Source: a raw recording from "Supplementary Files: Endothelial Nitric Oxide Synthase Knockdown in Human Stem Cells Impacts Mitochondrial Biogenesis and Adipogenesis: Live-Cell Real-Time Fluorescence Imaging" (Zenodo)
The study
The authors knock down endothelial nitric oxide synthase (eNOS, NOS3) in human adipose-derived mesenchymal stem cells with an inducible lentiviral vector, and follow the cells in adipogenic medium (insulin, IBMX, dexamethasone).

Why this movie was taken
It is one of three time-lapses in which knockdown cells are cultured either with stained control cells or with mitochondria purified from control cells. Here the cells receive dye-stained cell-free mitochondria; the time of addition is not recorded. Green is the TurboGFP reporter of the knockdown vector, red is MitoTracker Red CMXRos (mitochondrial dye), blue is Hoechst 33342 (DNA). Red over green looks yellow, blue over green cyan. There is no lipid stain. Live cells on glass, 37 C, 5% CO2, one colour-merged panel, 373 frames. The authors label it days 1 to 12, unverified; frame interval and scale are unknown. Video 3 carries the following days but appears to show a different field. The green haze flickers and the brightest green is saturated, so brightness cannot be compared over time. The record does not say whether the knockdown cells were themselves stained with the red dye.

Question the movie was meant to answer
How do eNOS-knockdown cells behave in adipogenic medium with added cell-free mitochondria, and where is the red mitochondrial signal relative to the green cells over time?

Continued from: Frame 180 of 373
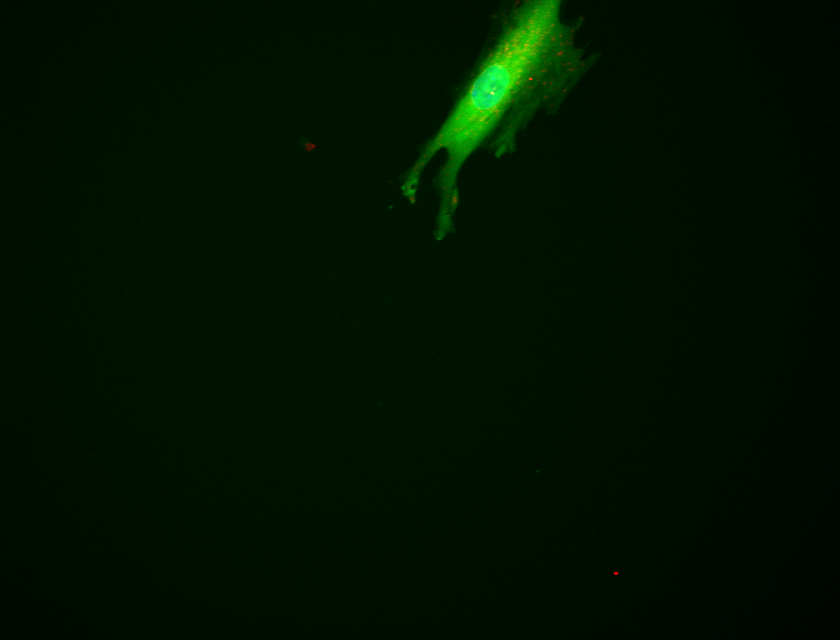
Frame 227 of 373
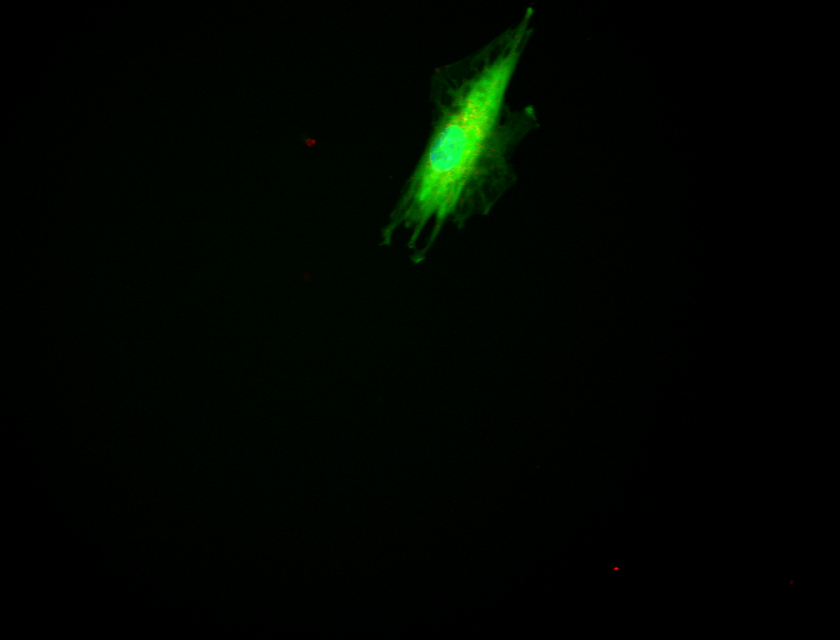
The stem cell has moved fully into view, then stopped travelling while its margins keep working. In an initial burst at frames 181-184 the old flank lamella let go and was drawn in, and the nucleus jumped forward by more than its own length; the fork then filled in with cytoplasm and the nucleus has since hardly shifted. Probably stored tension was released with that adhesion. The front breaks into several short fingers that lengthen and shorten, thin ribbed lamellae spread along both flanks, and the rear tapers to an anchored point. Probably opposing protrusions and adhesions now balance contraction. Reduced motility could accompany adipogenic commitment, but the cell remains flat and elongated, and earlier stalls proved temporary.

The stranded piece held its place as the cell spread around it, until I could no longer distinguish it after about frame 196. Overlap, fusion or engulfment could explain this, and any MitoTracker regained would be the cell's own cargo.

A group of tiny dark spots formed beside the nucleus and lasted about thirty frames before fading; small vacuoles seem likelier than lipid, but cannot be told apart here. MitoTracker stays densest around the nucleus, with little in the lamellae. The shed clump and lone particle remain outside, and a drifting MitoTracker particle passes near the front without visible capture.

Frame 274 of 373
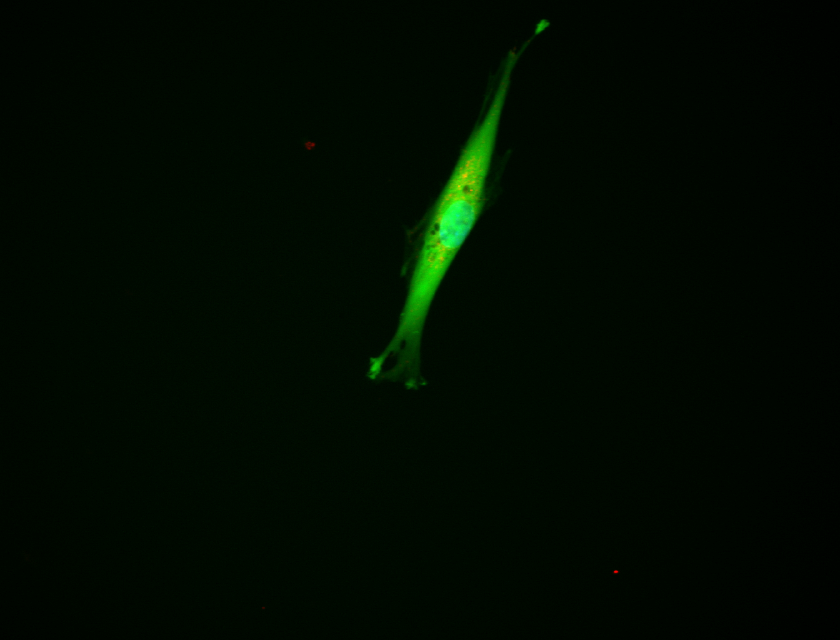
The stem cell has ended its stall by giving up its competing flank protrusions and repolarising into one long spindle, so the pause was not a sign of commitment. Its fingered front first drew together, then quickly sent out a single process, while the flank lamellae shrank gradually to thin strands. The nucleus followed slowly, moving farthest late in the interval. The process now ends in a forked foot with a concave edge between dense tips, probably two adhesion sites with membrane under tension between them. The opposite tip barely moved as its neck thinned to a bulb-ended thread, so rear release again lags behind traction.

MitoTracker grains stay concentrated behind the nucleus, with some now ahead of it and almost none in the foot, as if the organelles follow the body.

Several round, TurboGFP-excluding spots now lie beside the nucleus. Earlier ones changed position and shape, which favours vacuoles; early lipid droplets are possible if these persist. A MitoTracker particle drifted in from one side, was close to the cell at frame 257 and had moved on past it a frame later, so coming near was not enough for capture.

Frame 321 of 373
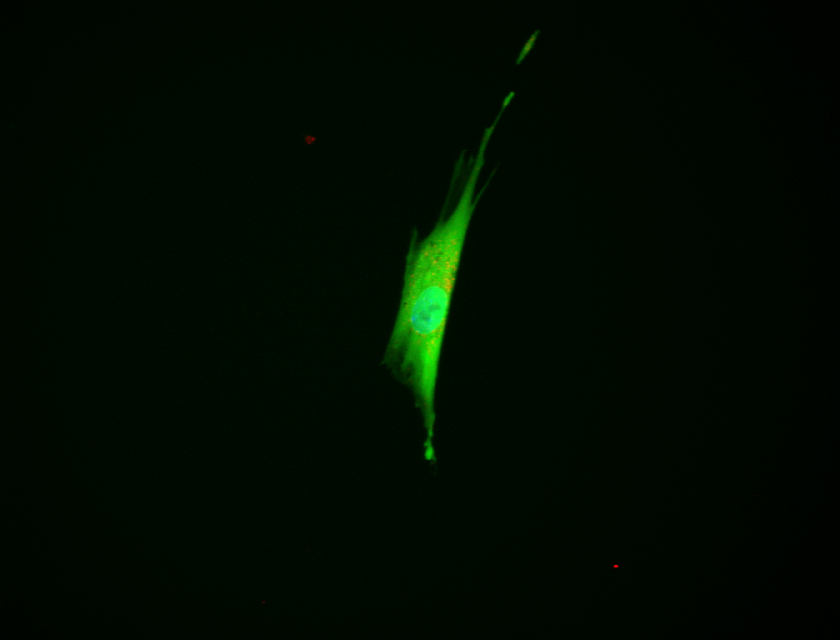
The stem cell keeps crawling toward its new front and sheds another piece of tail. As the nucleus advanced, with one brief pause, the rear neck stretched into a thread. Cytoplasm then spread back along part of it with ruffled edges, showing that the rear can still protrude. The thread later parted beyond this regrown tail, and the isolated end shortened into a spindle while the gap widened. Probably contraction exceeded the thread's strength before its far adhesion released, although a hidden tether is possible. The spindle holds TurboGFP and apparently some MitoTracker, adding another cell-derived source of extracellular signal.

At the front, the fork gave way to short fingers, then one process that thinned to a dense tip beside a ragged flank lamella. MitoTracker grains still lie mostly behind the nucleus.

The larger TurboGFP-excluding spots shrank, disappeared, returned and are now gone, leaving only fine mottling. This favours transient vacuoles over the early lipid droplets I left open. The cell remains elongated, and the older clump and lone particle stay untouched, so I see no uptake.

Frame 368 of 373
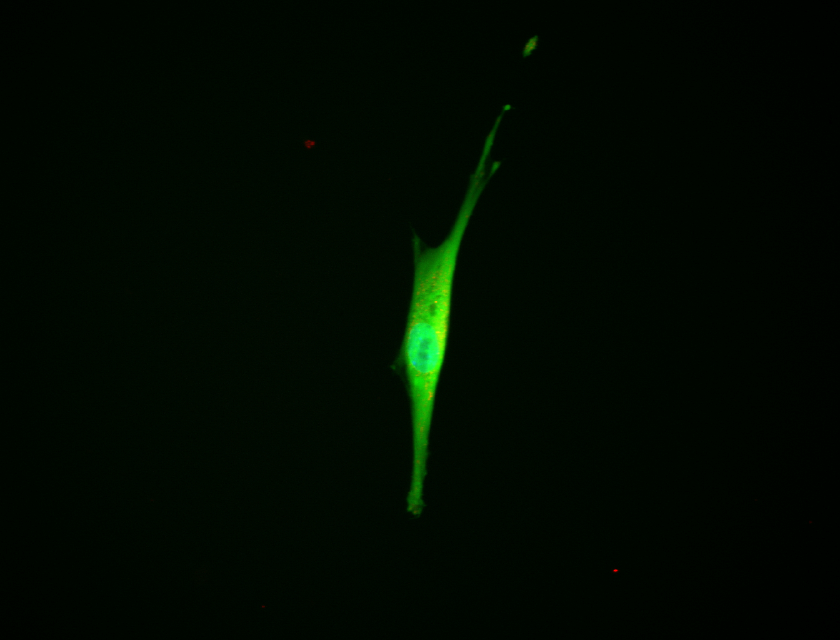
The stem cell narrows back into a spindle, and its forward crawl fades to a halt. The front process advanced only early in the interval and then stayed in place; the nucleus crept after it for longer, stopped and finally slipped back slightly, while the ragged flank lamella shrank to a small spike. Probably tension between two anchored ends now balances traction, as in earlier temporary stalls. The nucleus keeps its length and breadth, so the narrowing body is not visibly squeezing it. The front's dense tip split into two knobs, which later flattened into a blunt, rough end, suggesting that folding or ruffling there subsided.

The tail shortened a little and thinned to a beaded thread, then refilled partway with cytoplasm. The newest stranded spindle contracted further and stays separate. As the rear drew clear, it exposed bare glass where the earlier stranded piece was last seen. So that piece was not left in place: the cell probably took it back or carried it away, unless it came loose unseen.

A few MitoTracker grains now extend into the front process, though most remain near and behind the nucleus, again fitting delayed organelle transport. Small TurboGFP-excluding spots have reappeared behind the nucleus; without persistence they do not show lipid. The older clump and lone particle remain outside, so I see no uptake of free mitochondria or adipocyte rounding.

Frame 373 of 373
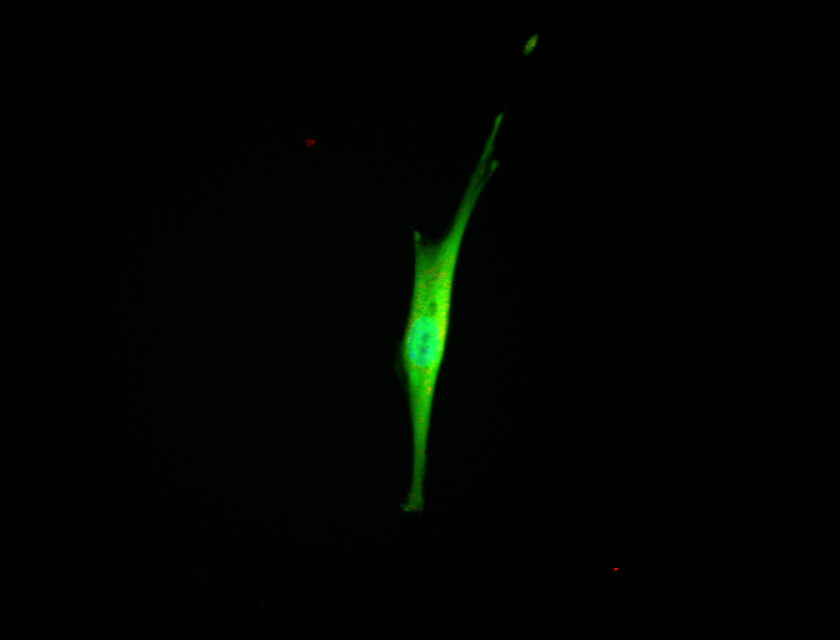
The stem cell ends the movie in its stall, held between two anchored ends and still adjusting them. The nucleus slips slightly back toward the tail while the front foot stays almost in place, flattening from a blunt knob into a small sideways flare. The tail tip loses its bead and shortens a little, so its outer adhesion probably gave way under contraction. The flank spike softens into a low veil, and the corner near the tail gains a dense tip, so protrusion continues without travel.

MitoTracker threads and grains remain mostly around and behind the nucleus. One TurboGFP-excluding spot there persists throughout, unlike many earlier ones, but a lone spot without a lipid stain could still be a vacuole.

The stranded spindle, older clump and lone particle stay separate. This cell therefore shows neither adipocyte rounding nor visible uptake of free mitochondria, though its internal MitoTracker signal cannot be traced to a source.

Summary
A stem cell crawls by pushing out actin-rich lamellae, gripping the glass and contracting its rear. This lone, TurboGFP-positive knockdown cell did so repeatedly, without lasting direction. From frames 1 to 43 it left its spindle form and stretched its old arm into a thread; by 90 it had recovered the arm and reversed. Its tail broke between 106 and 138, stranding a piece with MitoTracker signal. The cell reversed onto this piece, released it at 147, was joined to it by a strand at 165–168, and met it again from 176. After a sudden forward jump (181–184) it spread around the piece, which was lost to view after about 196; its site was bare glass by about 334. The cell stalled until 227 with many competing fingers, repolarised into a spindle by 274, shed another tail piece by 321 and stalled again by 368–373. Probably adhesion and contraction alternately favoured travel, recoil or breakage. MitoTracker signal usually stayed around the nucleus and reached new protrusions late. The cell stayed flat, with one nucleus and no visible division; the nuclear outline enlarged by about half, which could be flattening or growth. Frame interval is unknown, so these events cannot be dated.

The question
Partly. This one knockdown cell stayed elongated and motile, without adipocyte rounding or a lasting vacuole cluster (frames 1, 227, 373); without a lipid stain, small droplets cannot be excluded. MitoTracker signal was already inside it at frame 1 and stayed mainly perinuclear, entering arms and tails. Outside, a particle without visible TurboGFP settled at frame 14 and stayed far from the cell to the end, and a clump shed by the cell also remained separate. Other particles floated by, some close to the cell (103–134, 217–226, 254–259), without visible capture. I saw no uptake of free mitochondria, but earlier uptake, small events or uptake out of view or focus are possible. Internal signal could be native stain, transferred dye or transferred mitochondria; elsewhere this class of dye passes between cells without mitochondria [PMC10917768]. One cell without a control cannot show an effect of knockdown or added mitochondria.

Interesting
First, the cell shed tail pieces carrying TurboGFP and MitoTracker (138, 173, 321–373) and probably took one back (165–334). They could export mitochondria or mimic transfer when recovered. Shedding is fairly certain, recovery likely, disposal a guess. Genetically tagged host mitochondria and differently tagged donor mitochondria, imaged in 3D, would separate these sources.

Second, the cell repeatedly reversed and returned to its own remnant, especially at 138–180. Deposited adhesion material or tension may steer it, though chance is possible. Reversal is certain, guidance speculative. Many tracked cells on fresh versus previously crossed, patterned matrix, with eNOS-intact and rescued controls, would test guidance and any eNOS role.

Third, TurboGFP-excluding spots came and went beside ruffles (174–180), and others near the nucleus (184–214, 272–321). Macropinosomes or folds seem likelier than lipid near ruffles; confidence is moderate there, lower near the nucleus. Macropinocytosis takes part in uptake of isolated mitochondria by other mesenchymal cells [PMC4190914]. Fluorescent dextran, a lipid dye and a macropinocytosis inhibitor would distinguish them and test a mitochondrial entry route.

